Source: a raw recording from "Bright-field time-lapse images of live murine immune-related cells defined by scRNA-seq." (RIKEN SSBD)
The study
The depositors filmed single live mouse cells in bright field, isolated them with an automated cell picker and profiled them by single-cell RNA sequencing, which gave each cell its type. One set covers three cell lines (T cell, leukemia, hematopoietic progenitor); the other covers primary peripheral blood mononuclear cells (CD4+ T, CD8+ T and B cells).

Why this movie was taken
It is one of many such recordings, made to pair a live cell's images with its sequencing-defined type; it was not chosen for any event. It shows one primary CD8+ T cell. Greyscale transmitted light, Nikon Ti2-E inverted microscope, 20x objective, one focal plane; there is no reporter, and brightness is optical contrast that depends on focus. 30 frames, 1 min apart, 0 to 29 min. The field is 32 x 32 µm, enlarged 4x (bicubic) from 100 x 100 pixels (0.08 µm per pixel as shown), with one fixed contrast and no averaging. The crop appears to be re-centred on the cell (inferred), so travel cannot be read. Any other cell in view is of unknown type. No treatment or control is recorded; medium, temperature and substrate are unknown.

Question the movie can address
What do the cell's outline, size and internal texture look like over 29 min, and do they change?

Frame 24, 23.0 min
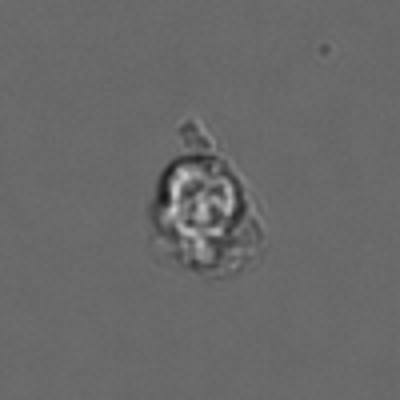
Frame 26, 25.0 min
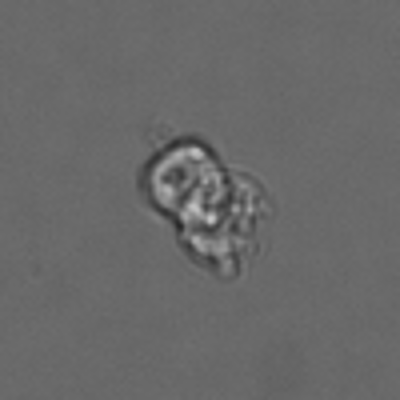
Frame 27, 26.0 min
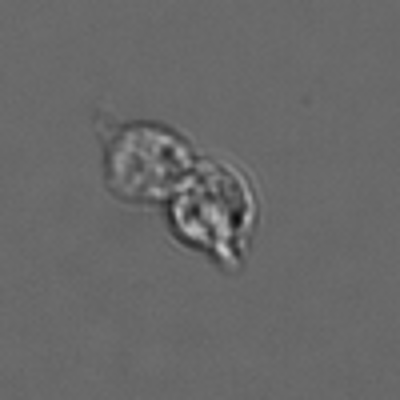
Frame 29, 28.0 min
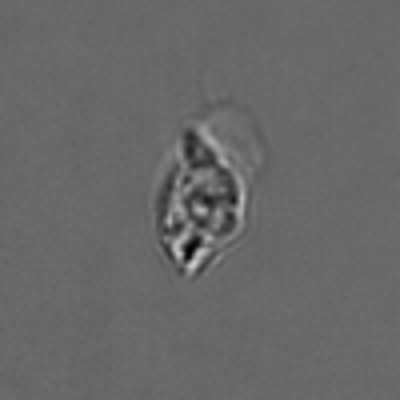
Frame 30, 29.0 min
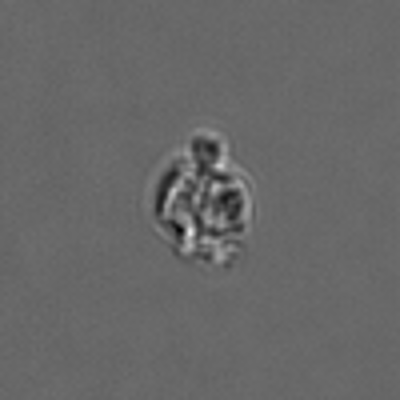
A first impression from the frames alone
The dense ball may be a second cell, so the tracked and sequenced cell could differ from the original knob-bearing one. Frames: the old knob, which marked this cell through the movie, stays on the pale lobe at 26-28 min. The re-centred view ends on the dense body, which has a different knob. The front lobe grows from a rounded veil (21-23 min) to a granular lobe (24-25 min) to a lobe as large as the rear (26 min), and the footprint rises by about half over the compact state. Inference: a cell under or beside the original could have emerged, with the knob-bearing cell then lost by the tracker. If so, the image-to-transcriptome pairing for this file is ambiguous. Against this, no separate cell is seen approaching and the front grows gradually out of the body.

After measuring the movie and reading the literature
A crawling T cell's old rear fades away
In one movie, a fast-crawling T cell briefly became two-lobed and its original rear part, with its marker knob, faded from view while the front part became the whole visible cell; one cell reshaping itself fits better than a hidden second cell, but the deciding wide-field view is not available.

The wide field, later frames, a nuclear label and this pick's RNA profile would decide whether a second cell took over; none is available. What follows favours one cell without excluding two.

Seen: in 1 event in 1 of 6 movies, a veil spreads from the front of a knob-bearing T cell at frames 22-24, thickens into a lobe, and the outline is two-lobed at frame 27. The rear, still carrying the old knob, then pales, and frame 30 shows only a dense body with another knob. Area peaks at 86.5 um2 against a median of 64.6.

The stills could not show travel. Registering the faint background recovers the crop's path; flipped-frame controls score lower and a speck coincides in two frames. The cell crawls 8-14 um/min over frames 11-25, then 14-18, away from the knob, consistent with a uropod. By hand landmarks, both lobes move 14-17 um per minute over frames 27-29 and their spacing falls from 7.0 to 5.1 um. An automated check of that failed its own control (0.71 against 0.72 in an unrelated frame), so co-travel rests on my reading.

Size is the strongest test. Synthetic pairs of whole cells at the observed spacings all measure larger than the real two-lobed cell, 16 of 16: 541-702 um3 against 430 at frame 27, and 514-678 against 392 at frame 28. The synthetic rims are stronger than the pale lobe's, and very small or perfectly stacked partners remain untested. Rear texture falls below all 180 sampled cores at frames 28 and 29, though not at 26-27.

Against one cell: at frame 27 the front alone already has single-cell proxy volume (264 um3) while 166 um3 remain behind, and the total is the movie's highest. Focus changes while the rear fades, and a lobe near best focus would pale without blurring, so emptying is inferred. At this speed a neighbour could be met between frames, and anything left at frame 29 would be outside the crop at 30.

I give one reshaping cell 0.72 and a second cell 0.20. No projection or averaging is recorded, so these did not make the lobes; single-plane focus and the moving crop may account for the paling and the disappearance. Five other movies lack the event, but all are round cells. The record has no paper. The nearest opened paper, PMC2276041, describes uropod polarity and squeezing; only this fading old rear is left, once, with its cause untested. An ambiguous RNA pairing is therefore not supported, and not ruled out.

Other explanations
(A) A second cell emerges or is met and the view switches to it, about 0.20. FOR: two distinct knobs; rear 6.9 and front 8.0 um wide; front volume proxy 264 um3 at frame 27, within single-cell range; with 10-14 um between frames a stationary neighbour could be met between two of them, and a trailing cell could leave the crop before frame 30. AGAINST: no neighbour seen beyond a speck; gradual growth of the front over about 5 min; size below 16 of 16 synthetic pairs. A cell stacked underneath is only partly tested: pairs offset by 2 um measure 71-79 um2, against 56-68 um2 in frames 3-21, but near-perfect stacking would leave no footprint, and a second cell smaller than those used was not tried. The synthetic pairs also have strong rims, which inflates their outline relative to a pale lobe.
(B) Rear lobe moves in z rather than emptying (can hold under one cell or A). FOR: knob contrast inverts at frame 25 and body contrast flips at 29. AGAINST: constant rim width, yet a lobe near best focus would also pale without blurring. Not excluded.
(C) A sac or fragment is shed outside the crop at 29-30, about 0.06. Untestable in this crop.
(D) Splice, codec ghost or blending, below 0.02: the ghost changes place and shape (best NCC 0.65 to frame 27, 0.31 unshifted) and the background path is continuous.
(E) Cytokinesis: not favoured; no rounding before it, and one lobe fades. Not excluded by outline alone.

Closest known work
Nearest opened: PMC2276041 (passages), review of T-cell migration: round body, narrowing zone, uropod 3-5 um long and up to 3 um wide, cell bodies squeezing through matrix gaps. Same: polarity, knob at the rear. Differs: no free two-lobed stage on a dish and no fading of a cell-wide old rear in the passages read. What is left as new is only that single, unexplained event.
PMC11809811 (opened, passages): motile T cells are prone to identity errors and occlusions need care. Same: the general worry. Differs: lineage tracking, not picking for RNA.
PMC10557721 (opened, passages): amoeboid-to-mesenchymal switch of T cells; passages returned do not describe an emptying rear.
PMC10257709 (opened): simulation motivated by lymphocyte shape change.
Abstract only: PMC9653407 (doublet imaging plus RNA), PMC11473597 (migrasomes), PMC7028084 (T-cell blebbing).

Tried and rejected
Automated template tracking of the rear lobe: no better than a control into an unrelated frame (0.71 against 0.72), so not used. Frame-30 search for a leftover ghost: nothing above background, but uninformative because of the crop. Two-frame-gap registration fails after frame 25 for lack of overlap, so late steps rest on single-step peaks (0.63-0.77). Footprint alone as evidence against a stacked cell: withdrawn as too strong, since perfect stacking has no footprint. Centroid models: contrast-weighted centroids stay near the crop centre at frames 27-28, while mask and box centroids move 12-27 px per axis, so centring may simply follow contrast; the depositors' method is unknown. A strongly brightened view saturated and showed nothing useful.
Could the processing have made it? No projection or averaging is recorded, so neither made the two lobes; single-plane focus could contribute to the paling, and the re-centred 32-um crop plus the end at 29 min hides approach, departure and the rear's fate.

